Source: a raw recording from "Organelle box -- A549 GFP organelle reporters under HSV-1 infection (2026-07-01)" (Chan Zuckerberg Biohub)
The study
Live A549 human lung adenocarcinoma cells, each well carrying one GFP-tagged organelle marker, are filmed uninfected or after addition of mCherry-tagged herpes simplex virus 1 (HSV-1) at MOI 3.

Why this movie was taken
It is one of 16 fields of the infected well B1 for the NPM1 marker; 9 uninfected fields come from well A1. The collection pairs an organelle reporter with label-free phase, viral and DNA signals over time; this field was not chosen for what it shows. Top left: GFP-NPM1 (nucleolus marker), maximum projection that may not span the cells' whole depth. Top right: label-free phase reconstructed from brightfield, one plane. Bottom left: viral mCherry, which fills infected cells, one plane. Bottom right: Hoechst (DNA), one plane. Spinning-disk confocal, 0.351 µm per pixel. Seven frames, at 0, 3, 6, 9, 12, 15 and 18 h after virus addition; cells can move, divide or detach unseen between frames. Fluorescence is reduced in size and shown at gamma 0.7 with fixed contrast; the brightest parts can saturate. Bleaching, drift and focus are uncorrected. Fields of one well may overlap and are not independent replicates.

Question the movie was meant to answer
Do the NPM1 signal, DNA staining, cell appearance and viral mCherry change over 18 h after virus addition, and if so when and in which cells?

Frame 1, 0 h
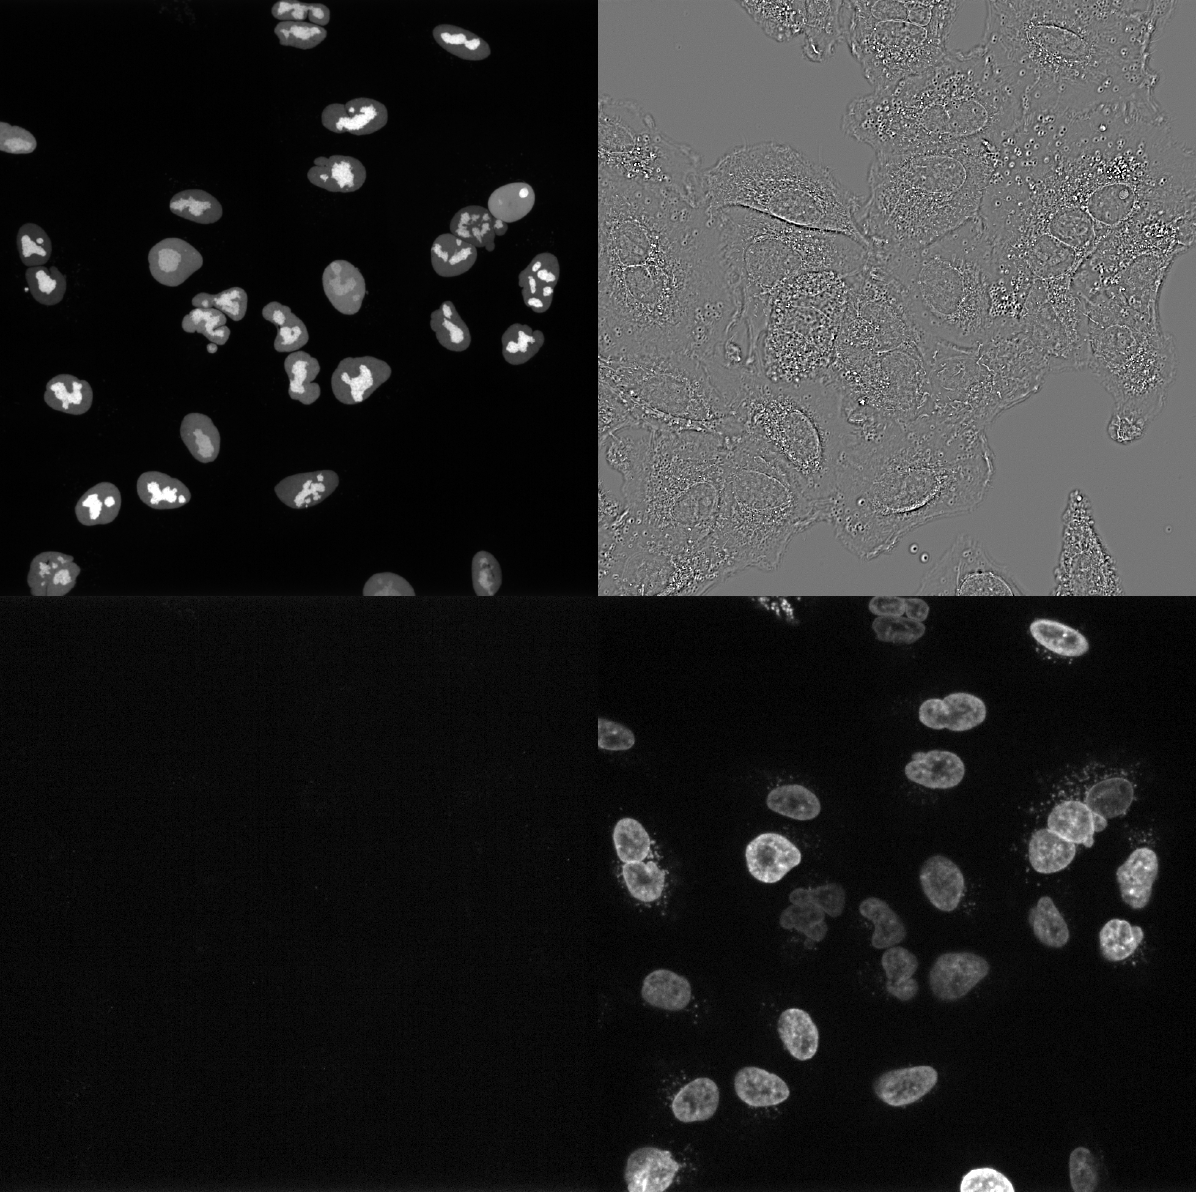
These A549 cells keep their ribosome factories, the nucleoli, inside flat nuclei. NPM1 forms pentamers that bind RNA and arginine-rich proteins, helping build the nucleolus's outer granular layer by phase separation while exchanging with a dilute nucleoplasmic pool. Its distribution therefore reports on nucleolar organisation, which depends on continuing rRNA synthesis. HSV-1 also works in the nucleus: in other studies, incoming capsids deliver DNA through nuclear pores, and growing replication compartments push chromatin to the nuclear edge and disturb nucleoli. The experiment asks whether and when that happens here, with mCherry reporting viral gene expression.

At 0 h the cells look uninfected. No cell shows mCherry above background, as expected before viral genes have been expressed; virus may already be bound without being detectable. Most nuclei concentrate GFP-NPM1 in large, irregular, lobed nucleoli over a dimmer nucleoplasm, and Hoechst is textured and spread through the nucleus, with darker nucleolar areas in some. The cells are spread in a patchy sheet with thin margins.

They already differ, though. A few nuclei have weaker nucleolar contrast, one holds a single compact round NPM1 body in a bright nucleoplasm, and some are lobed or fragmented. This variation, probably from expression level, cell cycle or stress, predates visible infection and is each cell's baseline.

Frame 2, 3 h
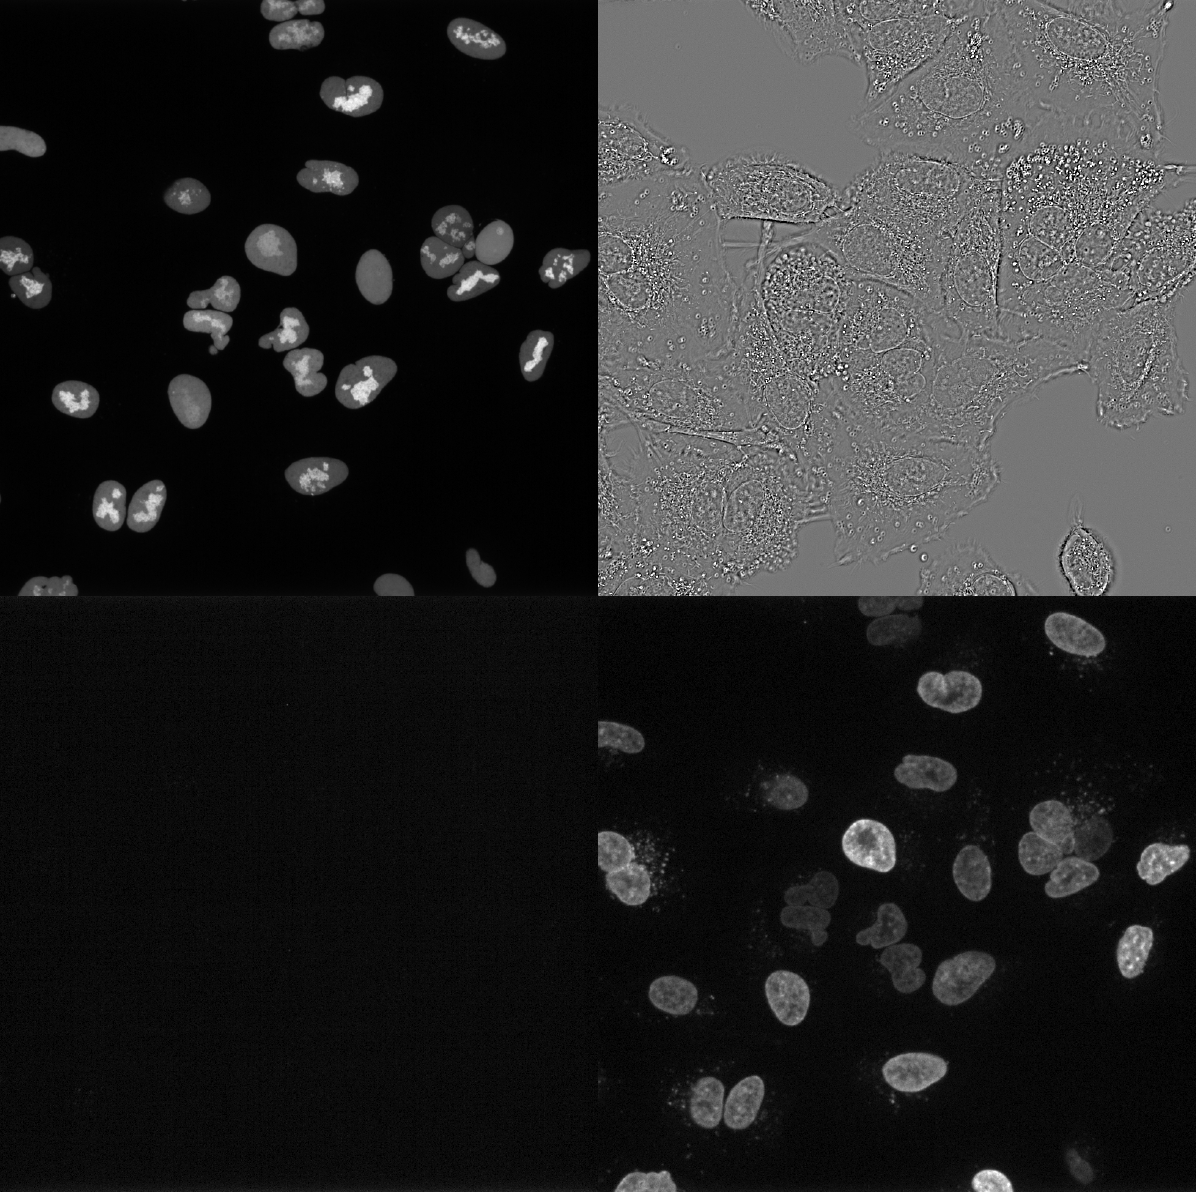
Nucleoli are loosening their hold on NPM1 in most cells before any viral mCherry is detectable. Among nuclei matched to 0 h, 21 of 25 have lost more than a fifth of their nucleolus-to-nucleoplasm contrast, and the field's median falls from about 4.3 to 3.0. The oval nucleus near the centre of the sheet, already low in contrast at 0 h, is now almost uniform, a second nearly matches it, and the single round NPM1 body has faded into its nucleoplasm. Elsewhere nucleoli keep their lobes but many look dimmer and more granular. Nucleolar signal drops by about a quarter while the nucleoplasm holds or rises slightly, so NPM1 is probably moving into the dilute pool; bleaching alone would dim both.

Uninfected fields imaged the same way keep a median contrast above 4 over this interval, so dye, light and ordinary variation do not explain the loss. Early viral gene activity below mCherry detection is the likeliest cause: the viral protein UL24 alone can relocate nucleophosmin in other cells (PMC3019417). A response to the inoculum itself is not excluded.

Hoechst shows no clear chromatin displacement to the nuclear edge. Most cells stay spread, although one isolated cell has contracted into an oval around a smaller, bent nucleus with diffuse NPM1.

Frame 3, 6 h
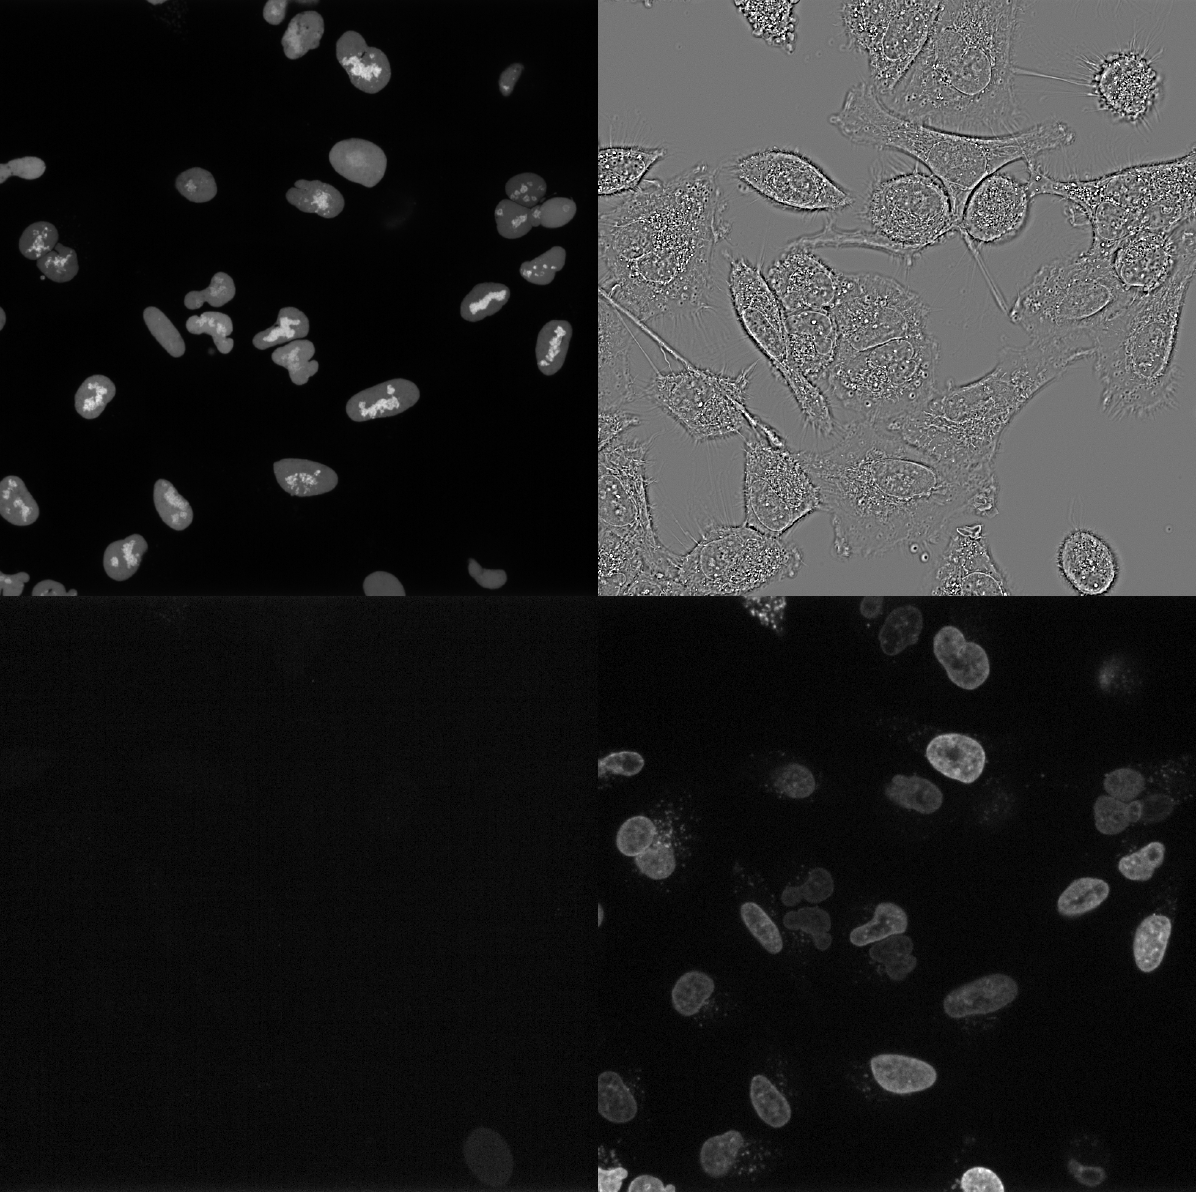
HSV-1 gene expression has become visible: the isolated cell that had contracted by 3 h now fills with viral mCherry. Its NPM1 was already diffuse, so nucleolar disruption preceded detectable reporter in this cell, strengthening the case for early viral activity. Its Hoechst now outlines a darker interior, as expected if a replication compartment is pushing chromatin outward, though the small, bent nucleus makes this tentative. A contracted cell at the left edge of the field shows the same change more clearly: chromatin that was textured throughout at 3 h now rims a dark pocket in a nucleus with diffuse NPM1. Its mCherry, like that of two or three other contracted cells, is only slightly above its surroundings.

The sheet is also opening. Many cells have narrowed or rounded, leaving gaps and thin retraction fibres, so cells cover about two-thirds of the field instead of over three-quarters. Uninfected fields fill in over the same time, which points to infection remodelling adhesions and cytoskeleton rather than to handling. NPM1 dispersal has deepened unevenly: a large nucleus with patchy Hoechst has lost most of its remaining nucleolar signal, and a touching pair now has smaller, granular nucleoli. Others keep bright, lobed nucleoli, suggesting that infection is asynchronous or has not reached every cell.

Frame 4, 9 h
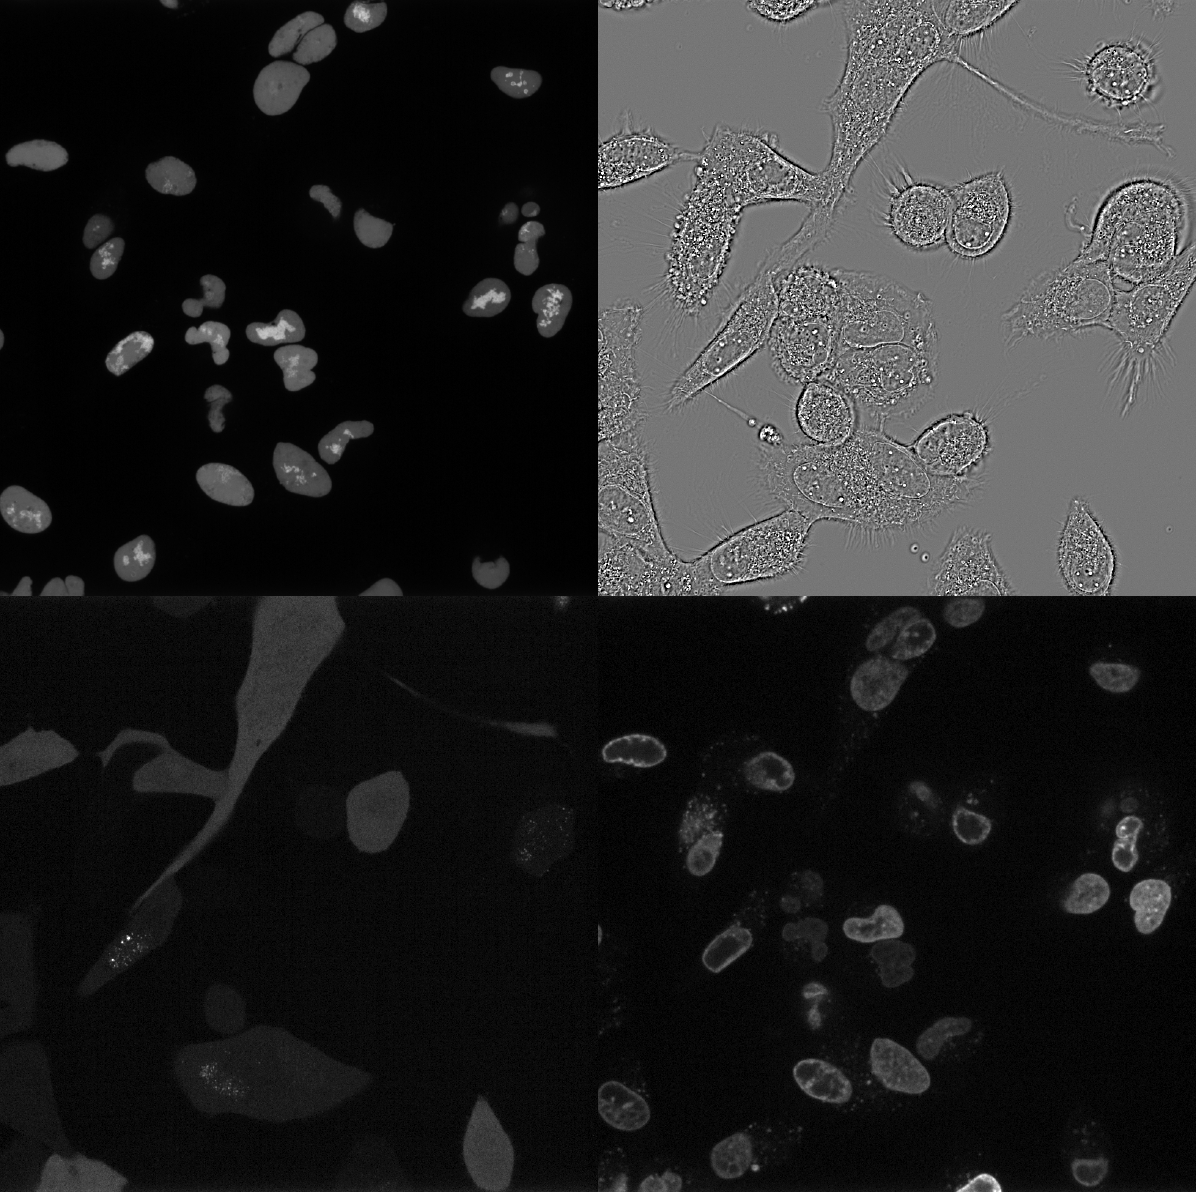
Viral gene expression is now widespread but uneven, and nuclear reorganisation tracks with it. Several spread and rounded cells fill with mCherry, others are only faint, and many show none. In several mCherry-positive cells Hoechst is a thin rim around a dark interior, while NPM1 is nearly uniform across the nucleus. This supports the earlier tentative reading: replication compartments are probably expanding and pushing chromatin outward while nucleoli lose NPM1.

The two events can separate. Nuclei in the large elongated positive cell have diffuse NPM1 without a clear chromatin rim, so dispersal may come first. A spindle-shaped positive cell instead keeps bright NPM1 patches against the rim, suggesting nucleolar remnants displaced rather than dissolved. Movement prevents confident matching to its earlier nucleus.

Neighbours without detectable mCherry, including part of the central cluster, mostly keep lobed nucleoli, arguing against a purely field-wide dye or light effect. Two adjoining cells, still outlined separately at 6 h, have probably fused: one large spread cell now holds two nuclei under even mCherry with no boundary between them. Bright mCherry puncta overlie one of these nuclei and the spindle cell's; they could be viral assemblies, but this is a guess.

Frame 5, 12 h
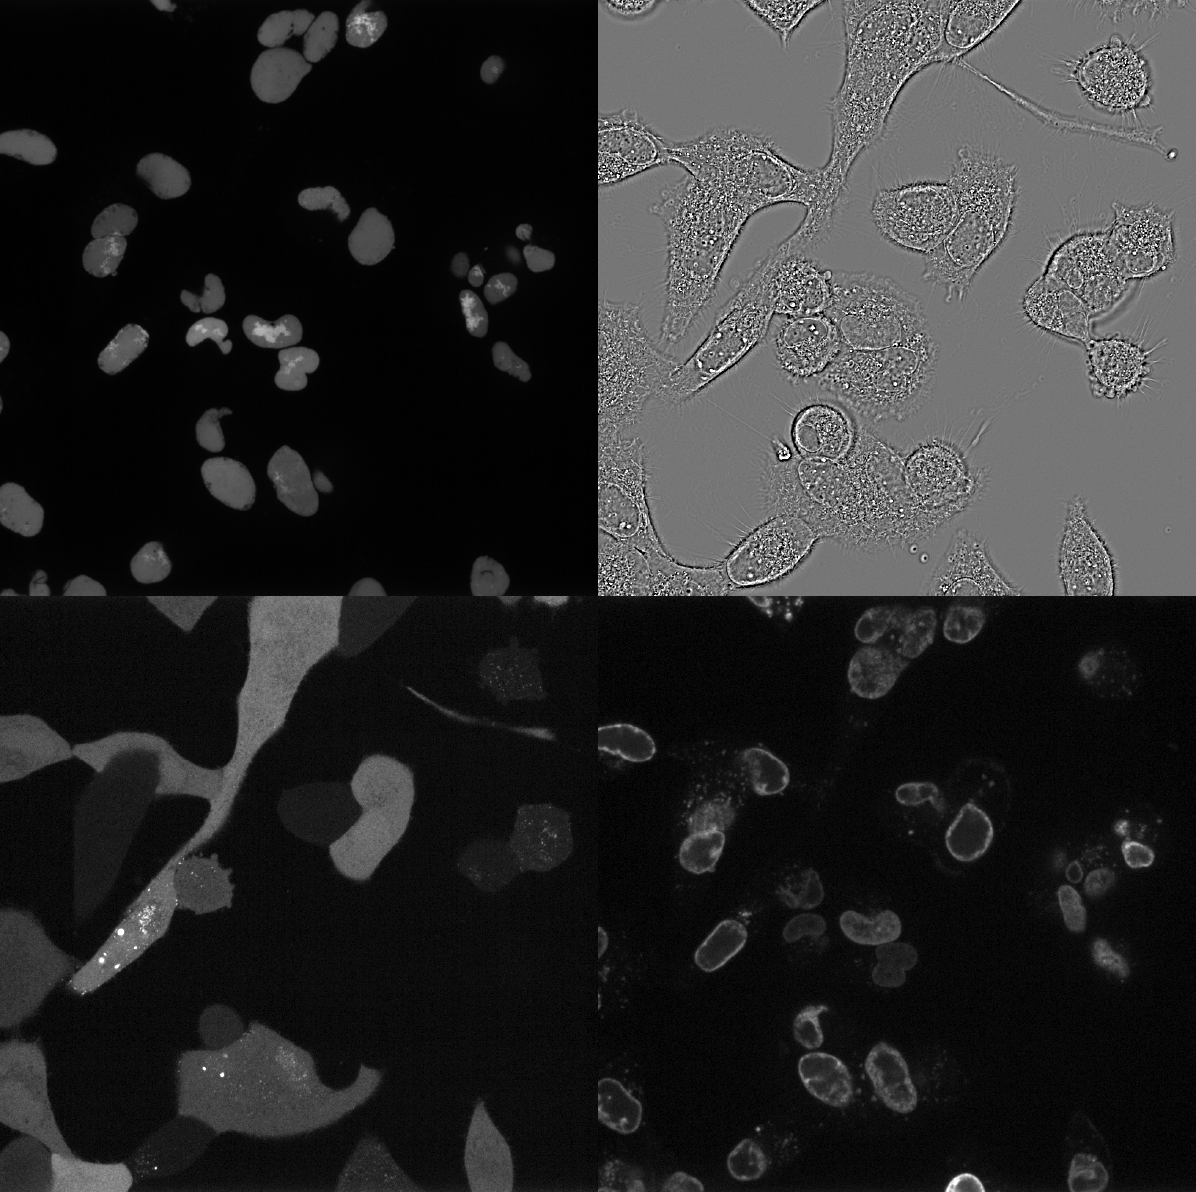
Infection is advancing on two fronts: viral expression is building in cells already positive and appearing in others. The long process-bearing cell and the spindle cell fill more brightly with mCherry, and a spiky rounded cell in the central cluster is now positive, its nucleus low in NPM1 contrast. Two close neighbours without clear mCherry retain bright lobed nucleoli.

Inside positive cells, nuclear remodelling has progressed. One nucleus of the contacting pair has enlarged, with Hoechst confined to a thin rim around a dark interior and NPM1 nearly uniform. Both nuclei in the large spread cell now have rims; the second, more textured at 9 h, has lost much of its granular NPM1. Expanding replication compartments probably drive this. The spindle cell's NPM1 patches are fading too, so displacement there may only have delayed dispersal.

That pair has re-spread, so rounding is not necessarily terminal. The spindle cell's mCherry puncta have brightened, with many beside the nucleus; vesicular or lysosomal accumulation is as plausible as viral assemblies.

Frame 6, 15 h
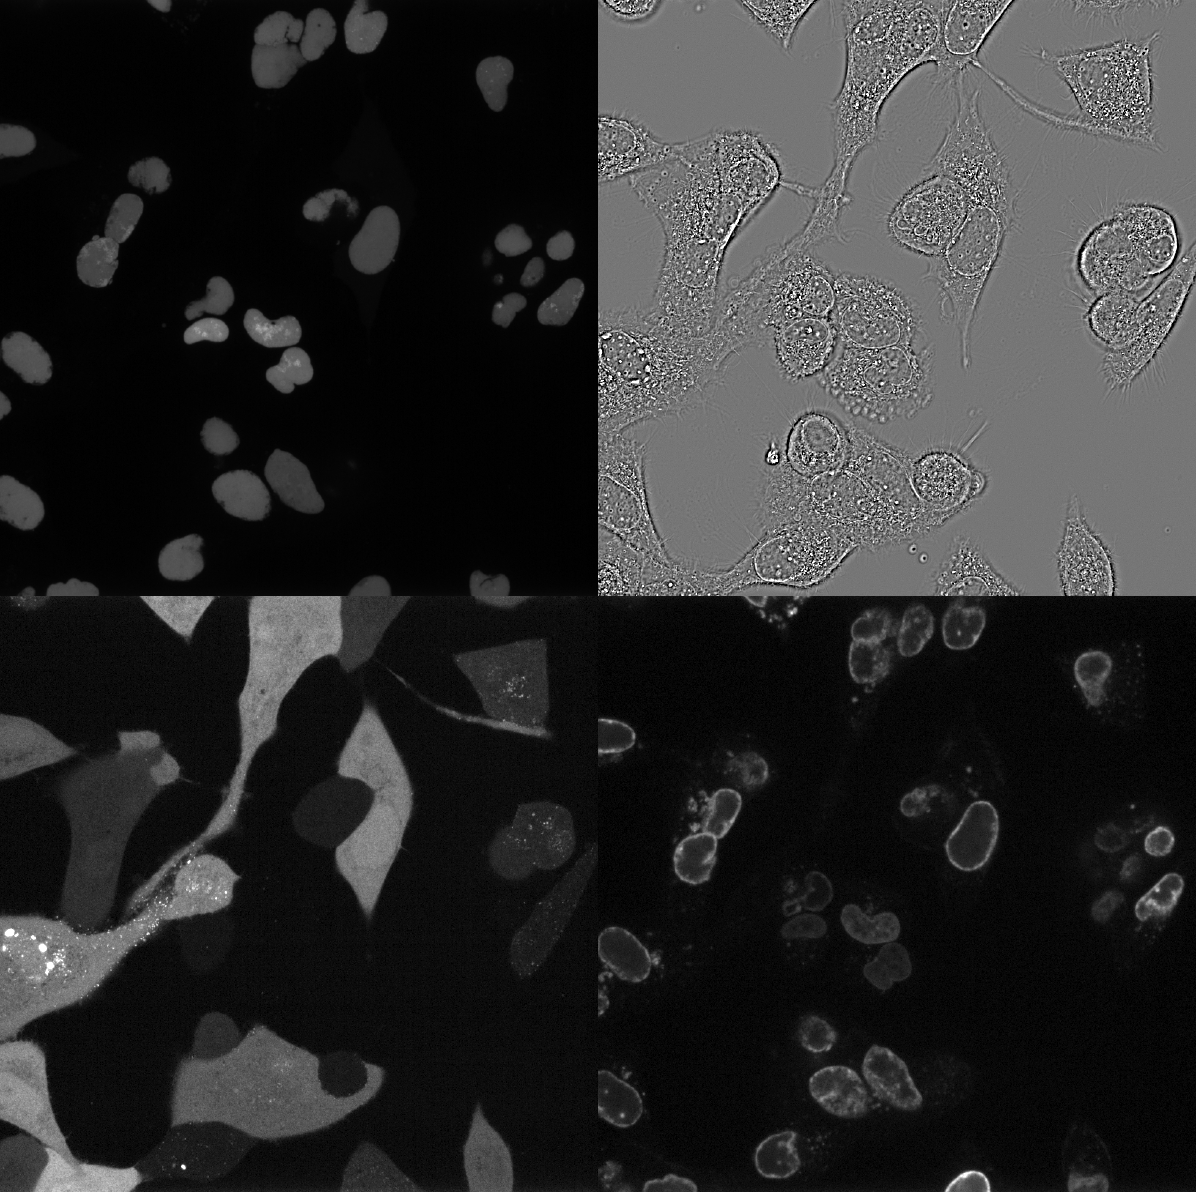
Nucleolar breakdown has now reached the cells that had resisted it, leaving NPM1 almost uniform across most nuclei; median nucleolar contrast is only about 1.3. The two central neighbours with bright, lobed nucleoli at 12 h keep only small bright remnants, and their Hoechst still shows no clear rim, again suggesting that NPM1 dispersal precedes chromatin displacement. One is now faintly mCherry-positive, so early infection is plausible. Uninfected fields keep sharp nucleoli at 15 h, so dye or light does not explain the loss in weak or negative cells; infection below detection or signals from infected neighbours could.

Chromatin is being pushed outward in more nuclei, including the touching pair near the sheet's edge. The contacting pair's mCherry-bright cell has stretched into a spindle, and a faint GFP haze, about 3% of its nuclear signal, fills its cytoplasm. The positive cell at the left edge shows a similar haze, perhaps NPM1 beginning to leak.

A spiky rounded cell has re-spread around a larger nucleus, while others remain rounded. The puncta-bearing spindle cell and the broad, dimmer cell it touched at 12 h are no longer separable: one evenly bright body occupies their place and runs through a punctate bridge into the rounded central neighbour. Their mCherry differed more than twofold at 12 h and is now similar, as expected if cytoplasms have joined. Fusion is therefore likely, although overlap cannot be excluded without a membrane marker.

